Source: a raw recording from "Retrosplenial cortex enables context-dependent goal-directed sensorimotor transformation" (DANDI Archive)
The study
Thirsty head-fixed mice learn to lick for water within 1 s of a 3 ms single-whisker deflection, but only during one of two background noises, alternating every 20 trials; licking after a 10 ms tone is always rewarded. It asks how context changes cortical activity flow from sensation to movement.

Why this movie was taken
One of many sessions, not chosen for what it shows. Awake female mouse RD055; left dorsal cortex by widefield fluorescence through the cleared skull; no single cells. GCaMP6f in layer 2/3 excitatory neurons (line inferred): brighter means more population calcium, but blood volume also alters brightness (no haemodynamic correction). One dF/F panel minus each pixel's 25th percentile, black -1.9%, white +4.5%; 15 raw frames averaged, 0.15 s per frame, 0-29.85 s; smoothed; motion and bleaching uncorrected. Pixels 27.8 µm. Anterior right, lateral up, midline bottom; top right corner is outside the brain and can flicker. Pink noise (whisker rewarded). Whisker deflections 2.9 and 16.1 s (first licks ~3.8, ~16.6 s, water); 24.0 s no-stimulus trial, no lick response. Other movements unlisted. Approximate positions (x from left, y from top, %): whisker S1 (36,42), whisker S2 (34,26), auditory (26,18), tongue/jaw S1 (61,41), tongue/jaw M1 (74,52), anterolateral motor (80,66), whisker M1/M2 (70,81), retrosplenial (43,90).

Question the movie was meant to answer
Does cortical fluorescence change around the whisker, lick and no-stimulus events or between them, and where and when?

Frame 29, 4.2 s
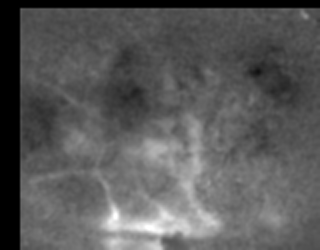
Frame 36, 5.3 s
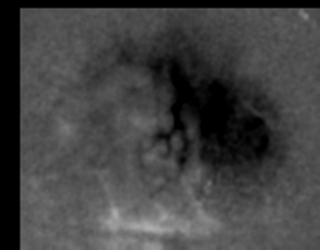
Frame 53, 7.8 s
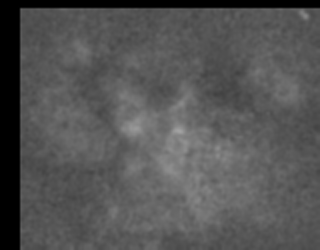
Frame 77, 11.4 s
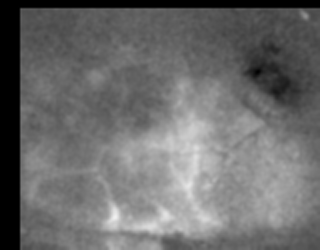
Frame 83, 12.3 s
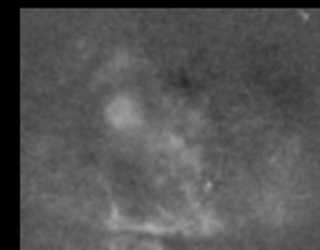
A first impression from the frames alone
Deep darkening follows rewarded licking, not simply the brightest local activity. Frames: after the first lick, the orofacial vessels and tongue/jaw S1 and M1 reach the display floor by 5.1-5.8 s, although tongue/jaw cortex had brightened only moderately. After the second reward, limb S1 reaches the floor at 19.5 s. Yet limb S1 also hits the display ceiling at 13.1-13.2 s without a recorded lick, and only mild dimming follows at 13.8-14.1 s. The 11.1-11.8 s event likewise leaves just a small dark spot. Established: blood flow usually scales with local activity and its duration. Inference: reward or drinking adds vasodilation that layer 2/3 GCaMP does not predict, perhaps through neuromodulators, interneurons, deeper layers or systemic circulation. A longer burst after reward (17.9 s is broad) or calcium masked by blood could explain the mismatch instead.

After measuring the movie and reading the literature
Deep cortical darkening occurs without recorded reward too
The deep darkening after the mouse licks for water is real and is probably extra blood; it tends to be deeper after rewards, but 4 of 13 bursts without a recorded reward, in 3 of 5 recordings, were followed by similarly deep darkening.

What could not be tested comes first. There was no video, no list of licks outside trials, no haemoglobin channel, and no reward varied with movement held constant. Cause and mechanism are therefore inferred.

After both rewarded licks in this mouse, tongue/jaw cortex brightens and then darkens deeply, reaching -2.4% and -2.2% in tongue/jaw S1. Limb S1 reaches the display floor after the second reward. Branching vessels darken to the eye, though a vessel mask from an independent frame gives a weak contrast of about -0.4. Image shift is small, and constant baseline subtraction or 0.15 s averaging cannot create dips lasting seconds. Blood absorption is the likely but unproven cause.

The first reader's comparison is partly right. In tongue/jaw cortex, 2 of 2 rewarded dips are deeper than 2 of 2 others, and out of proportion to the brightening. In limb S1, however, the 13.1 s burst is followed by -1.74%, close to the -2.09% after reward 1, and the limb bursts differed in duration from 0.6 to 1.95 s.

Across five movies with rewards, 10 rewarded licks can be compared with 13 other bursts. Rewarded dips are deeper on average in tongue/jaw cortex (one-sided p=0.024, uncorrected), not clearly in central cortex (p=0.21). This favours the first reader. But in 3 of 5 movies, 4 of 13 other bursts are followed by orofacial darkening as deep as a rewarded dip. In the same mouse, an unrewarded lick and a no-lick trial exceed both rewarded dips. In the GFP control, a non-trial event exceeds both rewarded dips. Recorded reward is thus not required for deep darkening; whether reward adds to it cannot be told.

My preferred reading is blood flow following movement or arousal bouts, of which rewarded licking is a reliable example (about 65%). Several measurements do not fit it neatly. The front-edge movement spot lasts 0.9 s at reward 1 and 0.75 s at 11.2 s, while the dips differ fivefold. Preceding brightness predicts pooled dips hardly at all (R2 0.01). One dip in the same mouse is fast and diffuse, which leaves room for a real calcium fall. Kernel models had too little skill to decide.

The passages I read of the source paper analyse the first 120 ms and do not report this late darkening; a supplement caption shows GFP controls. GFP changes inverse to vessel dilation during behaviour are published (PMC12119086), as are fidget-driven haemodynamics (PMC8802326) and reward-modulated blood signals in monkey V1 (PMC6493772). What remains new is small: where and when this known confound appears after licking, and that dark tongue/jaw cortex should not be read as inhibition without correction.

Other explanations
Reward- or drinking-specific dilation beyond local layer 2/3 activity, about 15%. For: event-level orofacial difference (p=0.024); a lagged kernel trained off-lick fails on main's lick dips (tongue/jaw S1 R2 -2.93); among 205 overlapping dips, the reward label explains R2 0.18 and the preceding integral 0.01. Against: 4 of 13 non-reward bursts in 3 of 5 movies as deep; no central effect (p=0.21); reward inseparable from licking movement; the all-times kernel is also poor (R2 -0.43 to 0.35 on lick periods), so kernel failure is not diagnostic.
Longer activity with calcium masked by blood, one ordinary kernel, about 35% as a contributor (overlaps the best explanation). For: limb dips follow duration in main. Against: pooled integral predicts almost nothing; tongue/jaw mismatch; no working kernel was found, so the first reader's refuting test was not met.
True fall of layer 2/3 calcium after movement, about 20% as a contributor. For: the 808 dip at 4.3 s comes 0.95 s after the lick and is diffuse; vessel contrast in main is weak with an independent mask. Against as sole cause: GFP darkens too.
Motion, light or display artefact as main cause in the main movie, about 5%: small shift, flat edges.

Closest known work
Nearest: PMC12119086 (opened, passages): GFP in behaving mice, widefield and two-photon; fluorescence changes comparable with calcium sensors, region-dependent and inverse to vessel dilation. Same: behaviour-linked change in a green signal without calcium. Differs: locomotion and visual stimuli, no licking reward in the passages read.
PMC8802326 (opened, passages): review; facial and body fidgets drive neural and haemodynamic fluctuations in head-fixed mice. Same proposed cause; no reward comparison found.
PMC6493772 (opened, passages): monkey V1 blood-volume responses entrained to the task, modestly stronger with higher reward, not predicted by spiking. Closest to the first reader's inference; different species and area, with electrodes.
PMC4922613, PMC7556878 (openings only): global haemodynamic component in mouse cortex; nNOS-neuron control of locomotion-evoked dilation.
Left as new: only the orofacial location and 1-3 s timing after whisker-task licking, with a few matched non-reward counterexamples.

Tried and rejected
Lagged linear kernel: low skill even on training times (R2 -0.2 to 0.23), so undecided. Gamma deconvolution: drifted, degenerate, not used. Pooled-dip regression: pseudoreplicated; replaced by one value per event with within-movie permutation. That permutation used two regions and one-sided tests without correction, and event rules chosen after seeing the data; it missed the 13.1 s burst in the orofacial trace. First spot ROI was misplaced, corrected; uninformative in 808. Vessel-mask contrast weakened with an independent frame.
Processing: only encoded movies were available. The per-pixel 25th-percentile subtraction is a constant offset and cannot create a dip; 15-frame (0.15 s) averaging and 0.8 px smoothing cannot create one lasting over 2 s. Percentile offset and black level do decide what counts as 'floor', and clipping hides true extremes. The short excerpt limits event numbers and could make the main movie's contrast look cleaner than usual.

